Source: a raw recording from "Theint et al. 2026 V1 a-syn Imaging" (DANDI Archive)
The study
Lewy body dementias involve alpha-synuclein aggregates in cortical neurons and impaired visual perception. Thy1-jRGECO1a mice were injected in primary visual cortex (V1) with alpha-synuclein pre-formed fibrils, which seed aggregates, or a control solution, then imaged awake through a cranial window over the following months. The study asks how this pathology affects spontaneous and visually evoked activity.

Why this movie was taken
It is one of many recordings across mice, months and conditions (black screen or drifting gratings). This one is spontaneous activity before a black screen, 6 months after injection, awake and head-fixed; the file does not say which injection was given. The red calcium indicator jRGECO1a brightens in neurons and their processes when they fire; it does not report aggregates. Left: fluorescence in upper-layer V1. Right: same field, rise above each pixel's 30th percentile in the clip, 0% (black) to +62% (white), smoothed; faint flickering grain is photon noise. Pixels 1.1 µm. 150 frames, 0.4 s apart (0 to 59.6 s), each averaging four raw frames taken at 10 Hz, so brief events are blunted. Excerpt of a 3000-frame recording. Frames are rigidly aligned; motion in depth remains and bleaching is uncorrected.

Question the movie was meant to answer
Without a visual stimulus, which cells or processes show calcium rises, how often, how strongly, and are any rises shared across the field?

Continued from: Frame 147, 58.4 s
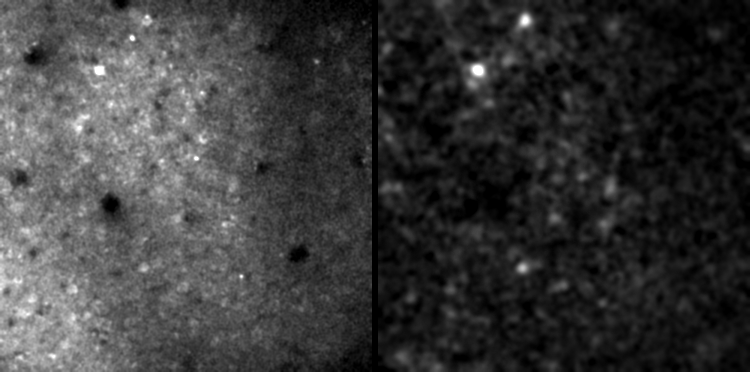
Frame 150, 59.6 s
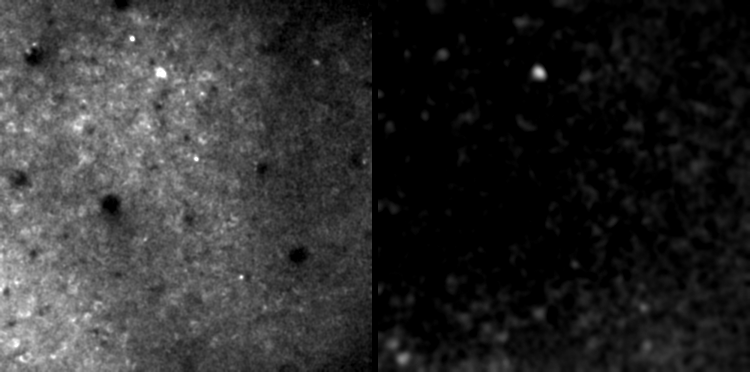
One neuron begins another burst as the rest of V1 sits in a new lull. Its soma, in the upper bright tissue, is weakly raised at 58.8 and 59.2 s, then becomes the strongest source at 59.6 s in the same place. It is the cell that fired at 54.8 s, also while neuropil was low, so its bursts do not need the shared drive. Neuropil around it is still below its usual level, and a field-wide recovery does not explain the jump.

The dominant soma at 58.4 s falls to about a third within 0.4 s and is near baseline by 59.2 s, the decay expected of this indicator after a burst. Its partner near the tissue edge fades in the same way. Neuropil sinks about 11% from 58.4 to 59.2 s while resting outlines stay sharp, so input to the mesh has probably fallen too.

By 59.6 s the lower edge and the dim flank recover first and the upper field lags, another uneven return of activity. The clip ends with sparse, changing somatic firing set against field-wide swings in neuropil.

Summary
Excitatory neurons in V1 admit calcium when they spike. jRGECO1a reports it in somata and in the surrounding mesh of dendrites and axons, and in V1 of Thy1-jRGECO1a lines the signal halves in under 0.2 s (PMC6181368). With the screen black, two kinds of activity overlapped. Somata fired short bursts that passed among changing small sets of neurons; some fired repeatedly, including a central cell around 12.0, 16.8, 19.2 and 23.2 s and a border cell at 42.8, 44.4 and 49.6 s. Neuropil rose and fell together across the field, with peaks near 5.6, 10.0, 40.4, 44.4 and 50.4 s and lulls near 15.2, 38.0, 45.2 and 54.4 s.

These swings are mostly real activity. Resting cell outlines, small steady spots and vessels stayed in place during the rapid falls at 24.4, 27.2, 40.0, 45.2 and 54.4 s, and the falls are within the speed of clearance. Brain movement is evident only at 36.0 s, as a sideways smear with slight changes to 37.2 s, and from 50.4 to about 53 s. A very small depth shift at other times cannot be excluded.

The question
Calcium rises appear in scattered somata and, more weakly, throughout the neuropil. Strong somatic rises reach 50 to 100% above baseline; most last under about 1 s, though some cells stay raised for about 2 s. About two thirds of roughly 200 strongly rising sources did so more than once in the minute. Four-frame averaging still prevents true spike rates. Rises are shared: neuropil ranged from 15% below to 19% above its usual level, one field-wide pattern held over 80% of its regional variation, and about four times as many local sources were raised when it was high as when it was low. Yet the cells differed from one rise to the next, and some fired during lulls, as at 38.8 and 54.8 s. An earlier recording of this mouse and one from another mouse show neuropil swings of similar size, so they are not special to this session. The clip cannot link any pattern to alpha-synuclein, since neither injection nor aggregates are shown.

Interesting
1. Neighbouring neurons can part within a second, as beside the large vessel at 27.6 to 28.4 s, and touching pairs were not clearly coactive more often than chance. Neurons may therefore share a broad input but reach threshold separately. Confidence is moderate, since near pairs are few. Longer recordings with many pairs, and multi-plane imaging, would test it.

2. Neuropil sometimes falls or recovers unevenly: the lower field was spared at 27.2 and 37.6 s and recovered first at 46.0 s. Input may leave and return to V1 as a spreading front, perhaps with changes in arousal. The unevenness is clear; the cause is a guess. Faster wide-field imaging with pupil and locomotion recording would test it.

3. A few small spots stay bright from 0.0 to 59.6 s while somata come and go. They are probably indicator held in lysosomes, known for jRGECO1a (PMC4846379) and seen in Thy1 lines (PMC6181368), though lipofuscin is possible. Spectral imaging, unlabelled littermates and lysosomal staining afterwards, plus phospho-synuclein staining to check for overlap with aggregates, would help.

